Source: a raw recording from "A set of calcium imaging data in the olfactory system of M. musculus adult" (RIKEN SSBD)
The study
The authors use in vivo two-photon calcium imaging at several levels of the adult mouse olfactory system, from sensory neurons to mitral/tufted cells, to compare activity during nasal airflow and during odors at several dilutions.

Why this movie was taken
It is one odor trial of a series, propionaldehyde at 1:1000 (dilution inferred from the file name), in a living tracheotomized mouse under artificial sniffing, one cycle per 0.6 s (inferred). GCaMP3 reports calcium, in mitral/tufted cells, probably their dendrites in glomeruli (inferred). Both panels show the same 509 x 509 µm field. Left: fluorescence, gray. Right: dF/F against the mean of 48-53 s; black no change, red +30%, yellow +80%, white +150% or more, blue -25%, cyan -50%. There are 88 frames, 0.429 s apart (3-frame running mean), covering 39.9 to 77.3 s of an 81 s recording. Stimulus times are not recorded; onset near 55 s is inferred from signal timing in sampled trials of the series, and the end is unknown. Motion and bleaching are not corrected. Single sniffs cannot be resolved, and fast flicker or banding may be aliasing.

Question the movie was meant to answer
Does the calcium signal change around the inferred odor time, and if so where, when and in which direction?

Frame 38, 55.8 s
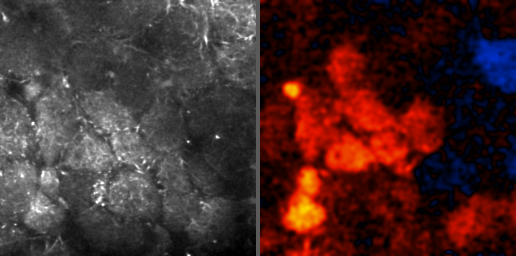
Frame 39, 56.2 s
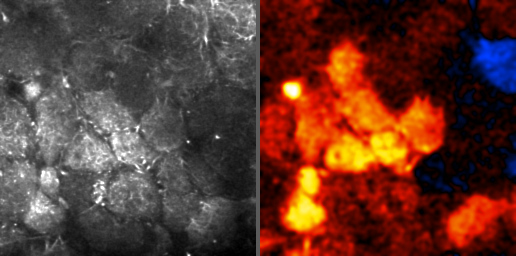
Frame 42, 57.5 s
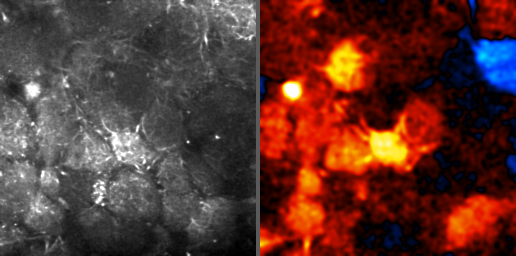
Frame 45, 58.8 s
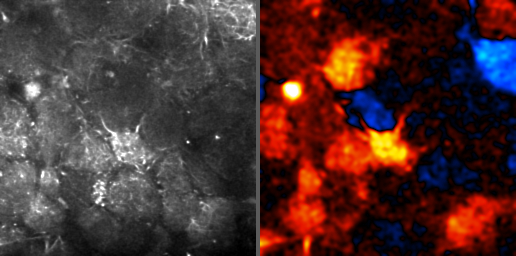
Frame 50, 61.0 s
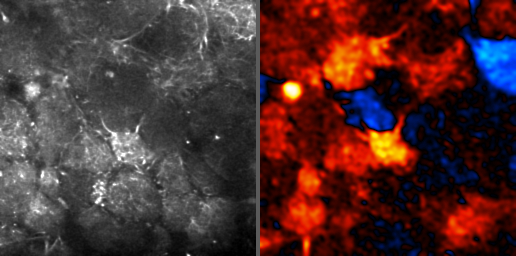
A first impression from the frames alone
Adjacent glomeruli respond to one odor as mirror images, and swap signs when it ends. Seen: across a sharp border, one glomerulus falls from 55.8 s to about -33% with no prior excitation, while its brighter neighbour rises 15-20%. After about 67.8 s the suppressed one crosses reference and overshoots to about 12%, and the excited one undershoots to about -9%. Established: mitral/tufted suppression can come from interglomerular inhibition or from reduced tonic sensory input. Inference: the two share either a local antagonistic circuit or two receptors driven in opposite directions; the rebound suggests active suppression rather than bleaching. The second trial repeats the suppression according to the notes. No background explanation covers the symmetry.

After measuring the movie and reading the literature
Odor dims one rhythmic glomerulus beside an excited one
In two trials in one mouse, an odor dimmed one rhythmically flickering glomerulus by about a third, weakened its flicker and was followed by a brief overshoot, while the excited neighbour did roughly the opposite without evidence that the two are specifically coupled.

What could not be tested comes first. There is no breathing trace, airflow control, sensory-terminal recording, other odor or second mouse, so this is a description of one pair of glomeruli in two trials, not a mechanism.

In the upper right, two glomeruli share a sharp border. With odor the lower dims to -33% without prior excitation while the brighter upper one rises to +20%. After odor the lower peaks at +12% and the upper sinks to about -8%. Trial 3 of the same field gives -31% then +13%, and +41% then -8%. Drift is at most 0.3 px and quiet regions stay within about 2%. The 3-frame averaging blurs onset times but cannot create opposite signs; it passes only 0.195 of a 0.66 Hz rhythm, so it hides rhythm rather than making it. Axial motion was not measured directly.

The mirror-pair claim is weaker. Between trials the neighbour's response grows 2.7-fold while suppression does not. Baseline correlation is not negative, and the lower glomerulus recovers 0.4-1.0 s before its neighbour decays. Since 99% of the field lies near an excited tile, adjacency says little; in favour of the pair, only 0.8% of distant tiles match its anticorrelation in trial 3, against 23% in the main trial. The sign swap is no rule: 10 of 35 and 15 of 36 suppressed tiles overshoot, none outside this glomerulus.

The lower glomerulus also has the strongest 0.66 Hz rhythm in the field, the value expected for aliased 0.6 s sniffs. In equal windows it falls during odor by 74% and 66% relative to brightness, and returns. A residual persists in the main trial. Excited rhythmic glomeruli keep or increase theirs, and image shifts show no such rhythm. So reduced ongoing, probably sniff-locked activity is the best description here (0.75). Yet rhythm does not predict suppression elsewhere: other strongly rhythmic tiles were excited more often than suppressed (53 to 13, and 28 to 13). Whether sensory input falls or bulb inhibition rises is undecided; recovery coincides with the central tuft's decay. The overshoot exceeds all 3-s baseline windows, though this glomerulus drifted before odor and began trial 3 at about +12%.

The nearest paper opened, PMC8059884, reports suppressed mitral/tufted calcium with suppressed glutamate; PMC11908152 reports mixed excited and suppressed glomeruli. Only this specific example is left as new, and the probable source, Iwata 2017, was not readable. It is a clean case of a known kind.

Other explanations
1. Local antagonistic pair. For: opposite signs, onset within one frame, high pair specificity in trial 3 (0.8% of distant tiles). Against: 2.7-fold change of the neighbour without more suppression (a saturated inhibition could still do this); no negative baseline correlation; suppression recovers before the neighbour decays. About 0.1.

2. Inhibition from other, strongly excited glomeruli. For: the central tuft is stable across trials (0.64, 0.59) as the suppression is, and its decay (67.98, 67.95 s) coincides with recovery at 68.03 s. Against: needs specificity, since other rhythmic glomeruli are excited. About 0.4.

3. Receptor-level inhibition or reduced sensory input. For: fast onset, no prior excitation, weakened rhythm. Against: not recorded presynaptically; residual rhythm in the main trial. About 0.4.

4. Axial motion, bleaching, display or averaging. Against: drift at most 0.3 px, no rhythm in image shifts, quiet regions within about 2%, sharp border, reversible, repeated. Axial motion is not measured directly. About 0.03.

5. Overshoot is a baseline wander. For: the +12% first frame in trial 3 and the pre-odor drift. Against: 3-s post means +9.2 and +10.7% exceed every 3-s baseline window in both trials. About 0.2. This concerns only the overshoot and is not exclusive with 1-3. Even if real, the overshoot does not prove active suppression.

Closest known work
Nearest opened: PMC8059884. Mouse mitral/tufted cells; suppressive calcium responses are nearly always accompanied by suppressed glutamate, read as reduced excitatory drive. Same: odor pushes ongoing activity below baseline. Differs: glutamate and calcium measured together. What is left as new here: only the specific example, one glomerulus whose rhythm weakens and then overshoots beside an excited one.

PMC11908152 (opened in passages): excited and suppressed mitral/tufted glomeruli in the same fields; suppression correlates with mean excitation across concentration. Differs: awake, concentration series.

PMC13116878 (opened in passages): a basal glomerular map partly driven by airflow that permits graded decreases. Cites airflow responses in about half of glomeruli.

PMC7335155 (opened in passages): sensory-neuron antagonism; inhibitory responses more easily detected in glomeruli. Cites Inagaki 2020 (not opened).

PMC6597857 (opened in passages): odor- and clean-air-linked suppression in mitral/tufted cells under artificial inhalation.

PMC7378796 (opened in passages): sniff-locked calcium in bulb neurons, also reported by Iwata 2017.

PMC3610170 (opened in passages): apparent offset responses through sniff changes in awake mice.

PMC6367436 (not opened, abstract): lateral inhibition from a few unorganized surrounding glomeruli.

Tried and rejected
- Proportional coupling of the pair: not supported.
- Adjacency as evidence: uninformative, because 99% of the field is near an excited tile.
- Sign swap as a rule: not supported. Main: 122 of 326 excited tiles undershoot, 10 of 35 suppressed tiles overshoot. Trial 3: 114 of 328 and 15 of 36. No overshooting suppressed tile lies outside this glomerulus.
- Baseline rhythm as a predictor of suppression across the field: not supported outside this glomerulus. The earlier contrast of suppressed with neutral tiles was largely carried by it: 19 of 26 and 16 of 30 tiles suppressed below -15% lie in its region, though the remaining ones are rhythmic too (median SNR 6.8 and 4.5).
- Complete loss of rhythm: not supported, a residual remains in the main trial.
- Pacing stopped during odor: rejected.
- Rhythm from image motion: not supported.
- Drift, saturation, repeated frames, bleaching: insufficient.

